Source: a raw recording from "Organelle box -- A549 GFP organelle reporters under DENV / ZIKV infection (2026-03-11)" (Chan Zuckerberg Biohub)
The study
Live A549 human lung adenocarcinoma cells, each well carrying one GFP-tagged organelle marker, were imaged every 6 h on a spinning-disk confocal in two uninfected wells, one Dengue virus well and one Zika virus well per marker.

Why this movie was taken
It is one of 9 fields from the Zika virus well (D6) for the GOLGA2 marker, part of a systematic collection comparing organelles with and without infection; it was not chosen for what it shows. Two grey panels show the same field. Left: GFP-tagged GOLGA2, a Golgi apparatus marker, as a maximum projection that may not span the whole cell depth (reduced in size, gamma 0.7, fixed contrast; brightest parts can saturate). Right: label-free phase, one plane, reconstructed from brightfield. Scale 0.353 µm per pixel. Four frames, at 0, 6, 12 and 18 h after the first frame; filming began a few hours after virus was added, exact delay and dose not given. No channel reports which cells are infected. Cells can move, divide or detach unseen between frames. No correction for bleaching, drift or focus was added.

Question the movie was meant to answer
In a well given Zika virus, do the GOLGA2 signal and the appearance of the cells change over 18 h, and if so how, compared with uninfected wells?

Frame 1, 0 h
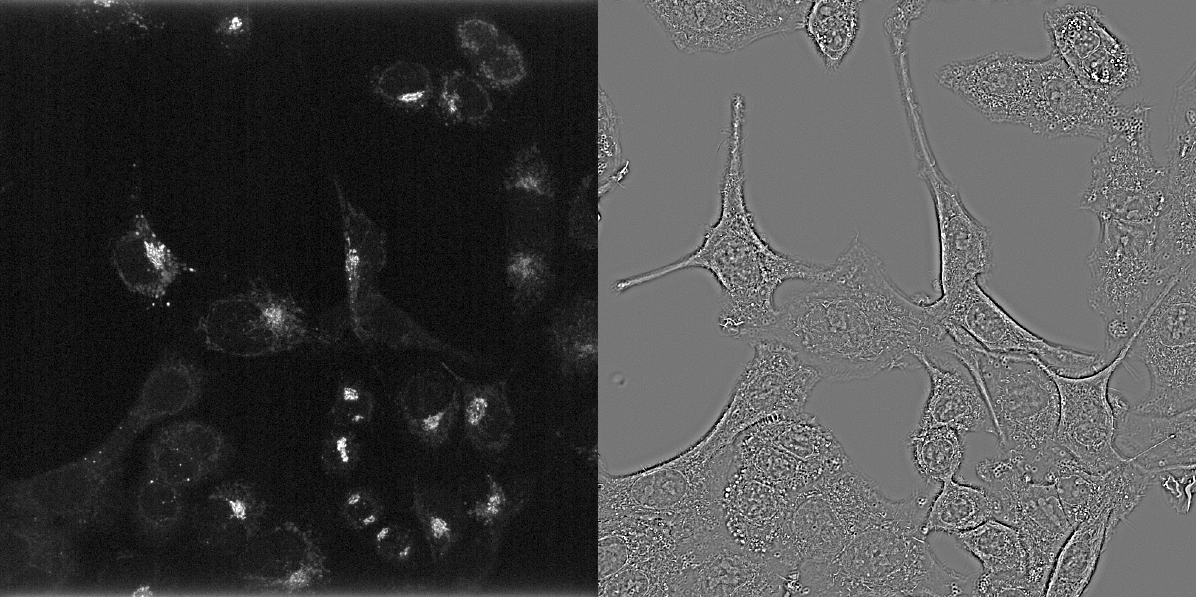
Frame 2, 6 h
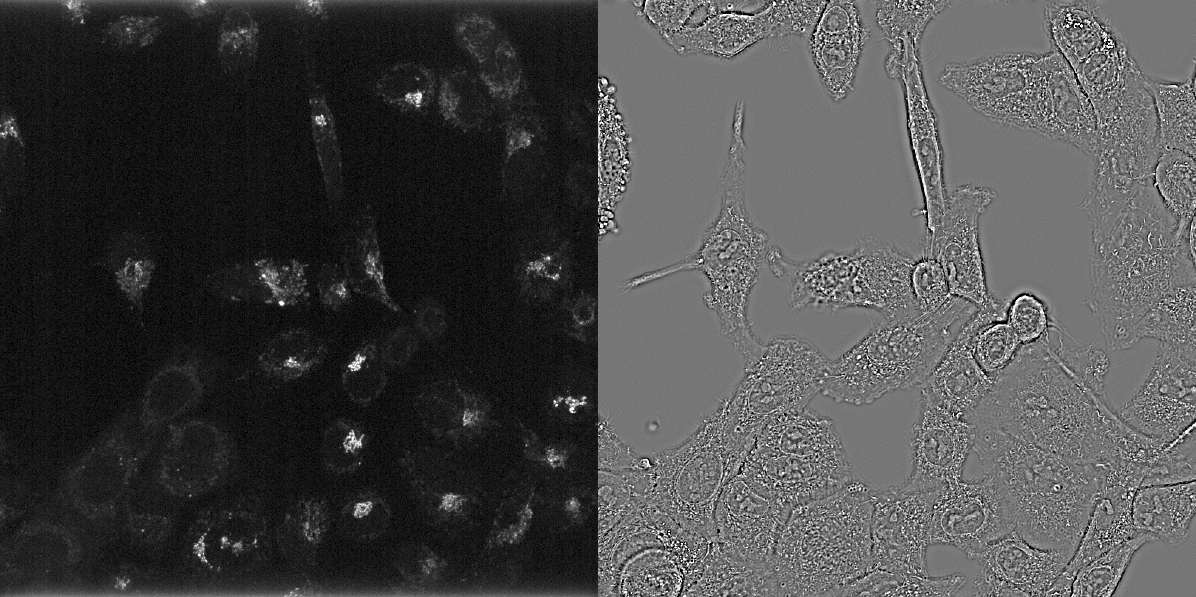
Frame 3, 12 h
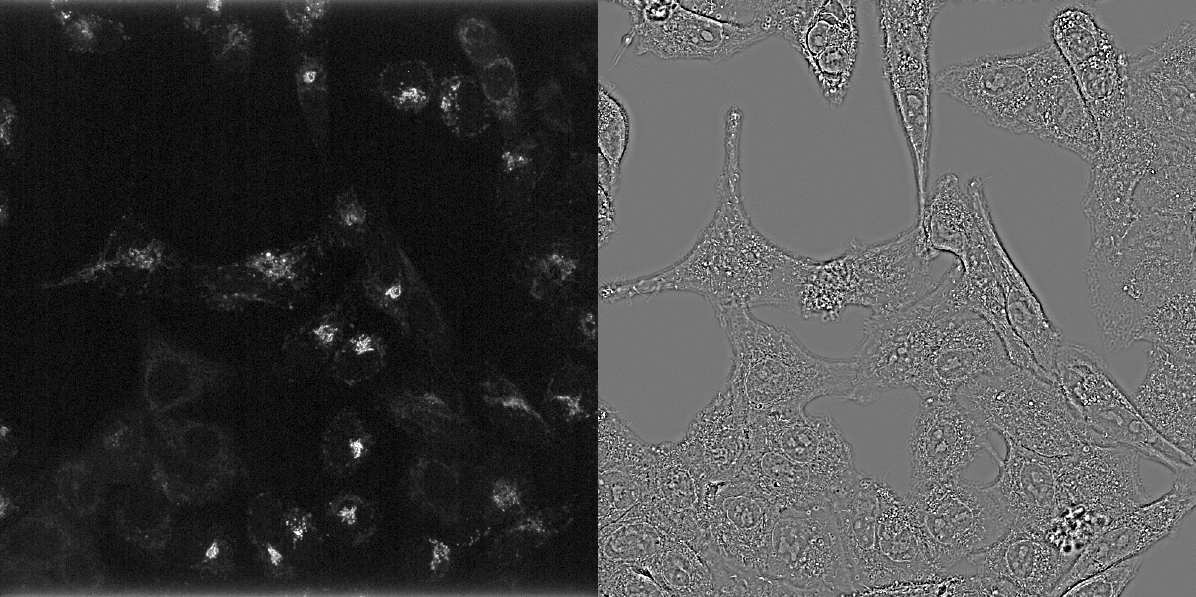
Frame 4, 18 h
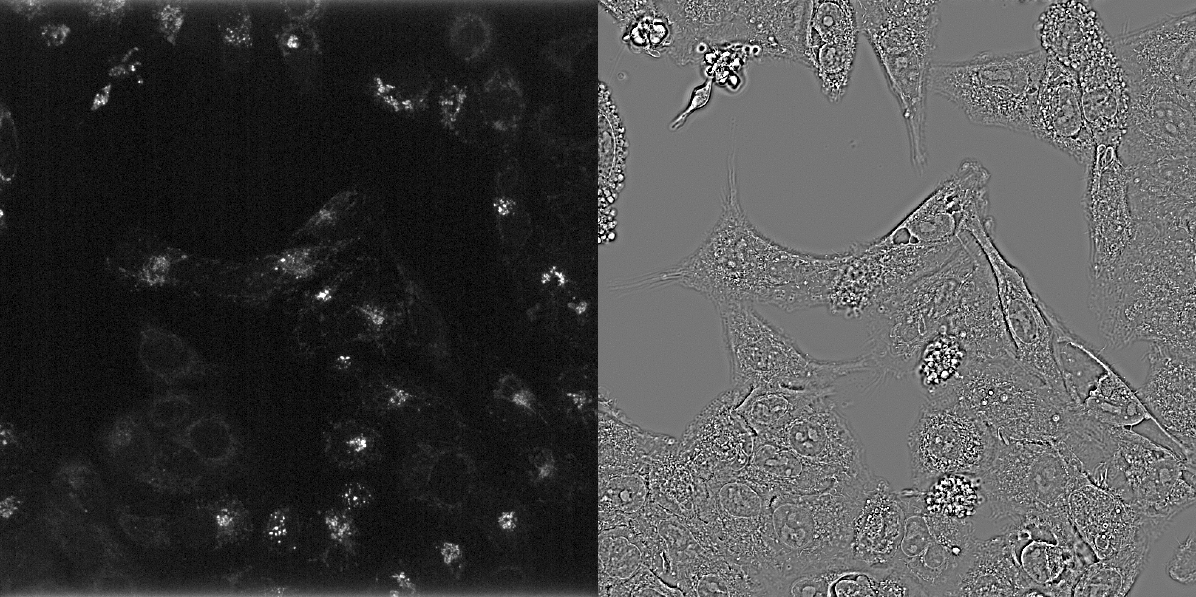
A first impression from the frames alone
A coarse vesicle mass persists for at least 12 h beside a disordered Golgi in a cell that stays attached. A dense vesicle mass of similar size is seen at 6, 12 and 18 h, while the adjoining GOLGA2 stays fragmented with bright blobs. The lower-cluster bodies are contracted by 18 h, so this cell seems to hold a stable vacuolated state without collapsing. It may be tolerated ER or endolysosomal swelling, a virus-linked compartment, or an engulfed neighbour being digested. The central position of the mass next to the Golgi would suit a collection point at the microtubule centre, but that is a guess.

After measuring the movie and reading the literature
One attached cell with a lasting vesicle mass
In a well given Zika virus, one attached cell shows a coarse patch of vesicles or surface blebs, of similar size in three frames spanning 12 hours, but whether the patch belongs to that cell or is a dead neighbour on it, and whether the virus caused it, is untested.

The tests this claim most needs, z-stacks, a nuclear or death stain and an infection marker, cannot be run on these movies. What follows is one cell in one well.

The mass is real. It is absent from the flat cell at 0 h and covers 312, 292 and 282 µm² at 6, 12 and 18 h (3 of 3 later frames), with texture about twice that of the cell's own cytoplasm. It sits 12-17 µm from the Golgi, where the nucleus was at 0 h (14 µm), and no other nucleus is visible in the cell. It therefore covers the nuclear position, which disfavours a gathering point at the Golgi. Blebs project past its lower edge, so some of it may be on the surface.

Several results speak against a simple reading. Mass and Golgi moved together in only 1 of 2 intervals, and a neighbour moved the same way in that one. Small GFP spots lie within the mass at 12 h. In ZIKV_5 a similar body lies beside a clear, separate nucleus at 18 h, as a dead neighbour would. Golgi spread rose from 3.3 to 5.6 µm, then 4.2 and 4.1; uninfected medians are 2.2-3.2 and one upper quartile is 4.2, so the disorder is modest.

Strict counts of large coarse objects at 18 h are 5, 7 and 5 in three Zika fields, 1 in a Dengue field and 0 in two uninfected fields. Yet the strict test includes some rounded cells and cell edges and misses the target mass, so these counts do not link this mass to virus. Fields of one well are not independent, and ZIKV_4 had such a body at the first frame. That body, 511-569 µm², is seen in 4 of 4 frames, the only repeat.

Could processing have made it? The phase panel is one reconstructed plane, so focus can change how coarse a mass looks and cannot place it in depth. The GFP is a maximum projection, so signal under or over the mass looks as if within it. Display gamma and saturation affect Golgi brightness, not the phase mass. Six-hour gaps make identity an inference.

My explanation, inferred, is a degenerating but attached cell (about 50%), against a dead neighbour on or in it (about 35%). Virus or ER origin and tolerance are untested.

The nearest work I opened reviews Zika-induced ER vacuolation and paraptosis-like death; Zika-infected A549 cells that bleb are also reported. New is only one label-free case lasting three frames beside a Golgi marker.

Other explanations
1. Dead neighbour or apoptotic bodies lying on, or taken up by, the cell: about 35%. For: bleb-like margin, no nucleus visible through it, several bead-like bodies in the same field at 18 h, the ZIKV_5 example beside a clear nucleus, small GFP spots in the mass at 12 h, independent movement from 6 to 12 h. Against: no compact second Golgi, no contraction in 12 h, no second nucleus for the host.
2. Ordinary endolysosomes or lipid droplets, or a focal-plane effect: about 10%. For: uninfected cells have many perinuclear granules, and the target mass does not pass the strict test that uninfected fields fail. Against: those cells keep a clear nucleus and no bleb-like margin.
3. Different objects at each time: about 5%. 6 h gaps leave it open.
Zika-driven ER vacuolation is a sub-case of the main explanation, about 10% overall, untested: no infection or ER marker.

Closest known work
Nearest opened: PMC6971992, a review of time-lapse and electron microscopy work (Monel et al. 2017, not found by search in a check, not opened) showing extensive ER-derived vacuoles and paraptosis-like death in Zika-infected cells. Same: vesicle-filled cells with Zika. Differs: there ER origin and death are shown; here neither. What is left as new: one label-free case, with a Golgi marker, of an attached A549 cell keeping such a mass for three frames.
PMC7697661 (opened): Zika-infected neural progenitors, vacuoles and apoptosis by electron microscopy; fixed, other cells.
PMC7349056 (opened): Zika in A549; RIG-I knockouts die by apoptosis and confluency of wild type is unaffected; infected cells shrink and bleb at 4 days. Same line; later and other genotype.
PMC10754076 (opened): live imaging of perinuclear Zika ER compartments, 50-300 µm². Similar size only; theirs are ER-marked.
PMC6249643 (opened): label-free live imaging of virus damage and blebbing; other viruses.
PMC7508361, PMC9555206 and PMC5915449: search openings only.

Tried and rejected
Low phase-variation threshold outlined whole cells. First 18 h Golgi spread (8.3 µm) included neighbours; tighter box gave 4.1. Texture autocorrelation cannot tell vacuoles from blebs. The looser large-body count gave one in each uninfected movie at 0 h. The strict count picks up contracted bodies but also a dividing pair, rounded cells and cell edges, and misses the target, whose score peaks at 31.5, 33.5, 31.7 with no region above size; it says fields differ in bodies, not that the target differs from controls. At the lowest threshold of the sweep uninfected frames give 0-1 and ZIKV_2 at 18 h gives 14, including false hits. Drift: phase correlation failed (shifts of up to 249 px); the GFP one (under 2 px) may follow fixed background, so drift is not measured. Population Golgi spread did not separate ZIKV from uninfected.

